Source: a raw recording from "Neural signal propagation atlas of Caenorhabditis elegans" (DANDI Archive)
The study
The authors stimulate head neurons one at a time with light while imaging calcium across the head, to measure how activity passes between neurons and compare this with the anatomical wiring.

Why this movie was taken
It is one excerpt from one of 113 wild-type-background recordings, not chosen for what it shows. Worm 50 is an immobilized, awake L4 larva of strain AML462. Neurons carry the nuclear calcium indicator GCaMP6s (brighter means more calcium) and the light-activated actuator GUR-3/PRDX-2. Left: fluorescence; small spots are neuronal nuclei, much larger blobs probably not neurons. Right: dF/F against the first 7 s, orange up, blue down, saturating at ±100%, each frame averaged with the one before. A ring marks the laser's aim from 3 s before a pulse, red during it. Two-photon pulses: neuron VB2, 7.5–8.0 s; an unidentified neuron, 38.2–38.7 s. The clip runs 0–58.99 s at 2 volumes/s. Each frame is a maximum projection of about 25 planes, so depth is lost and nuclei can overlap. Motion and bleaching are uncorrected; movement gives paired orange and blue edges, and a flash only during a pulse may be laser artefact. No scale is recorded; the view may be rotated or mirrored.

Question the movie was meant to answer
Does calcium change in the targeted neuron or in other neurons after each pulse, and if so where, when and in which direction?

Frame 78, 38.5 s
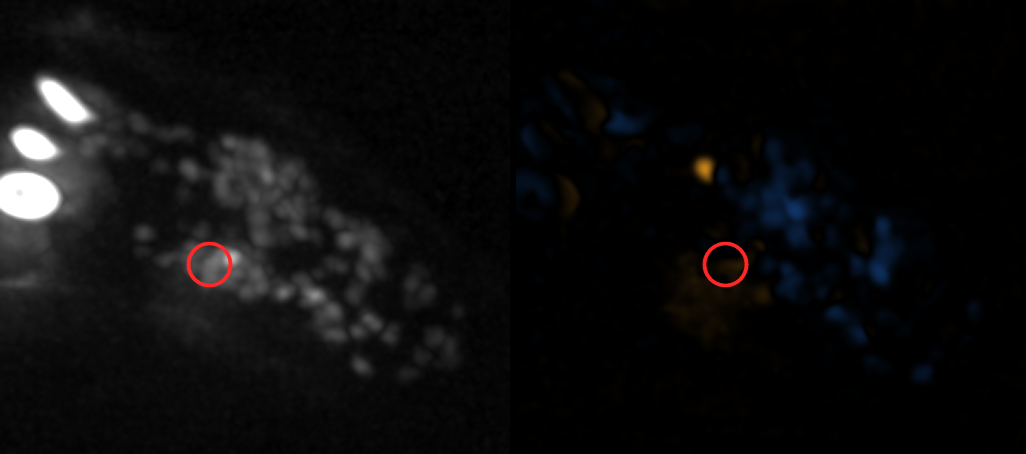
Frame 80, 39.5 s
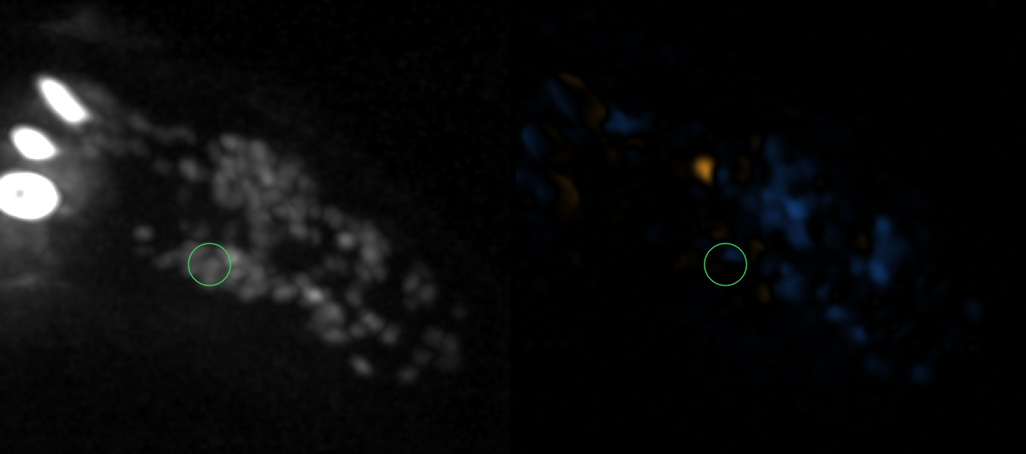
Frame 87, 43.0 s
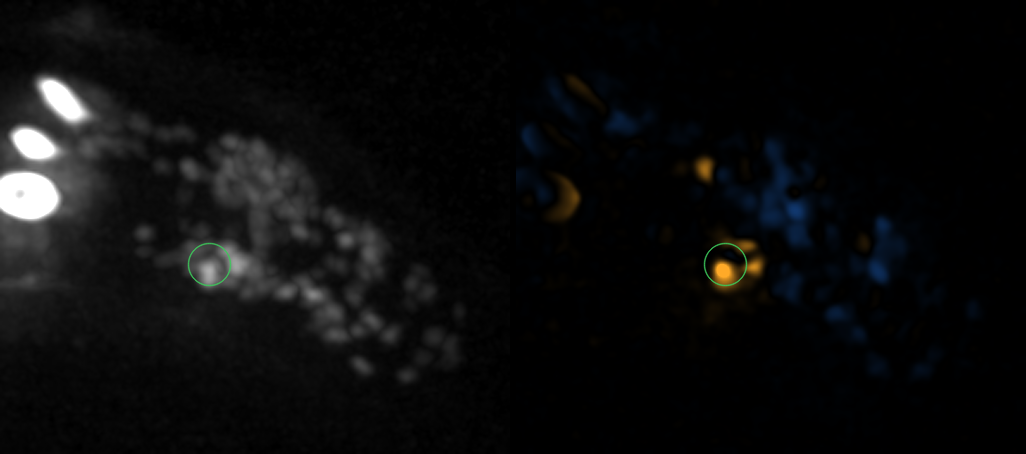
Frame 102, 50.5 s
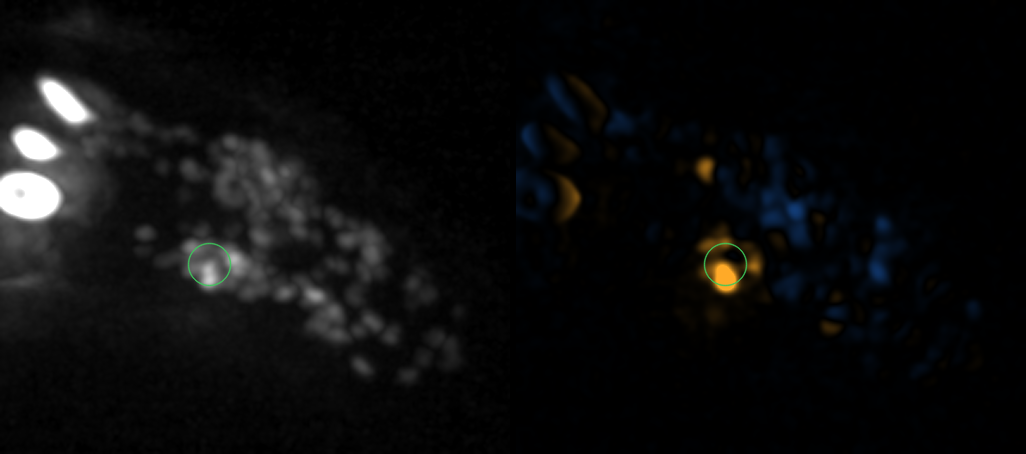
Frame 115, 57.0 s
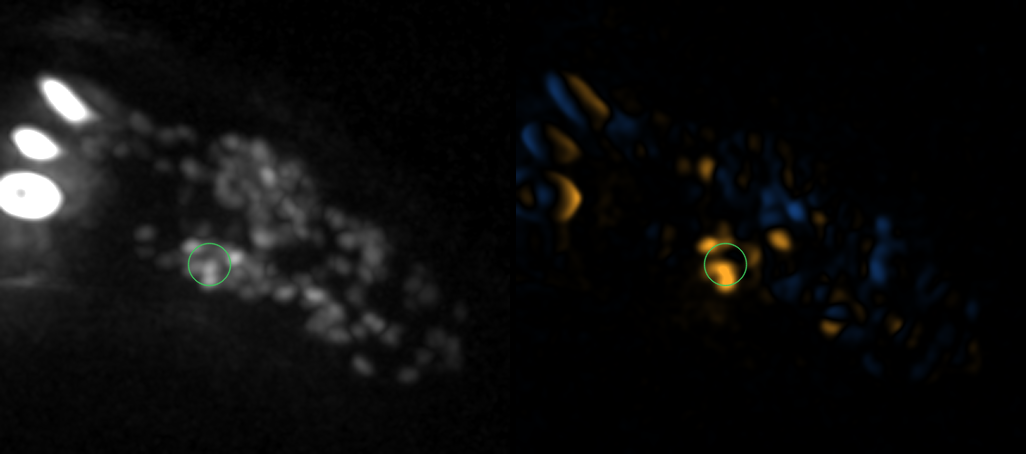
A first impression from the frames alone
A non-responding gap at the aim, surrounded by strongly activated cells. Frames: tissue just nose-ward of the aim centre drops abruptly by 39.0-39.5 s. It stays at or below baseline to 59.0 s while cells around it rise: the main nucleus away from VB2, the nose-ward companion and cells toward VB2. Known: GUR-3/PRDX-2 senses peroxide and GCaMP can be bleached by focused two-photon light. Inference: the cell nearest the focus may have lost indicator or been damaged, while neighbours carrying the same actuator were excited by stray light or by peroxide diffusing from the focus. That would be spread without any synapse and could pass for local connectivity. A small displacement, or a silent cell at the centre, would look the same.

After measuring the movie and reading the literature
Brief dimming at laser aim, not lasting gap
After one of twelve laser pulses examined, a nucleus-sized patch near the aim dimmed by about a quarter and regained its pre-pulse brightness in about 2.5 seconds while several neighbouring cells lit up, which is probably a short optical after-effect of the laser rather than a lasting gap, although the cause was not tested.

Cause is untested: single planes, the red channel, altered pulse energy and actuator-free worms would be needed.

The second pulse was aimed into a packed cluster of nuclei. The first reader saw a nose-ward patch go dark and stay dark while cells around it lit up, and suggested that the cell at the focus had lost indicator or been injured while stray light or peroxide excited neighbours.

The abrupt dimming is seen, at 1 of 12 pulses measured. A patch about 4.5 raw pixels from the ring centre, at most nucleus-sized, falls by about a quarter in the first frame after the flash. In the same movie, none of 2,706 pulse-free disc-times both fell as far and recovered as soon, although 25 fell as far. Surrounding tissue did not shift in-plane. The patch was as bright as neighbouring nuclei beforehand.

The lasting gap is not there. The patch regains its pre-pulse brightness by about 41.5 s and ends 20-35% above it. It looks silent in the coloured panel because that panel compares with the first 7 s, when the patch was brighter than just before the pulse. Against fast recovery, neighbours' light may spill in; a rough unmixing gives recovery over 10-20 s. Either way, permanent damage is unlikely.

Neighbours do rise, most from 40-41 s and two left-hand cells at 43.5-46.5 s. The nucleus 2.5 raw pixels from the ring centre rises threefold and may be the intended target. One upper-right cell was already rising before the pulse, then jumped at it.

I favour a brief optical after-effect (about 50%): bleaching with refill or a reversible dark state. The step and smooth return fit this better than inhibition (inference). Reversible dark states of GFP over seconds are published, and the authors bleached a red label in single targeted cells with the same laser. Against it: eleven of twelve pulses show no significant dip, VB2 in this worm would have shown one of this size, and the flash is not centred on the dip. The other five movies are weak evidence, since an injected 25% dip was caught at only 1 of their 10 pulses.

The maximum projection could itself produce a dip if one nucleus moved in depth or changed overlap; the panel's two-frame averaging and fixed early baseline produced the apparent persistence, and this excerpt holds only one pulse at this target. I measured the unaveraged left panel.

Whether light, peroxide or wiring excited the neighbours cannot be decided. Responses cluster near the aim (4 of 6 nuclei within 4 raw pixels), as blur, the target and local wiring also predict; the paper says most close neighbours do not respond. What remains is a caution about display baselines and pulse after-effects.

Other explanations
1) Depth or shape shift of one nucleus in the projection: about 20%. For: depth is lost, and the upper-right neighbour rises at once. Against: surrounding patches move <=0.16 px in plane; timing locked to the pulse. Axial shift is untested.
2) Chance: about 15%. One event among 12 pulses searched; with 75 times per test, at least one extreme is not rare. Against: 0 of 2,706 same-movie controls have the shape.
3) True calcium decrease: about 10%. For: other cells lose signal spontaneously. Against: step onset and quick return.
4) Lasting damage or indicator loss: about 5%. Against: raw and unmixed signals return to pre-pulse level.
Neighbours: stray light, peroxide, or wiring cannot be separated. Nuclei above +30% over 12 pulses: 4 of 6 at 0-4 raw px, 4 of 8 at 4-8, 4 of 16 at 8-12, then 12% of 33, 8% of 52, 6% of 80, and 0-2% beyond 35. Blur, the target itself and local wiring predict the same.

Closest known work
Nearest: PMC10632145 (opened in passages): same laser, strain and off-target question; deliberate bleaching of tagRFP-T in the targeted cell. Left over here: one brief GCaMP6s dip in a stimulation trial.
PMC4169462 (opened in passages): GFP enters reversible dark states over seconds, mimicking bleaching recovery; cultured cells, not GCaMP6s in worms.
PMC11228852, TWISP (opened in passages): same actuator and indicator, argues that light to the soma spares neighbours; no dip in the passages read.
PMC11098512 (abstract only): direct excitation of nearby opsin-bearing cells contaminates connectivity maps; photocurrents, not calcium.
PMC9521893 (abstract only): GUR-3 and PRDX-2 in peroxide sensing; no laser-generated spread.
PMC4575167 (abstract only): light converts GCaMP green to red; different excitation.
PMC7939456 (opened in passages): FRAP of unrelated nuclear bodies, not relevant.

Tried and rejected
Lasting gap: rejected by raw traces against pre-pulse baseline. Worm drift: rejected in plane only. Empty tissue: rejected, F0 about 53. Dip common to all pulses: not seen at 11 of 12, but injected 25% dips show the test is insensitive at 9 of 10 other-movie pulses, so a small universal dip is not excluded. 'Patch smaller than a nucleus': withdrawn, it depends on threshold. Light moving from the dip to the upper-right cell: gain (3,750) is over three times the loss (1,150), so simple displacement does not account for it, though calcium could add. Gaussian unmixing kept only as a rough check. Pixels under the drawn ring are unusable, so dip measurements are inside it.

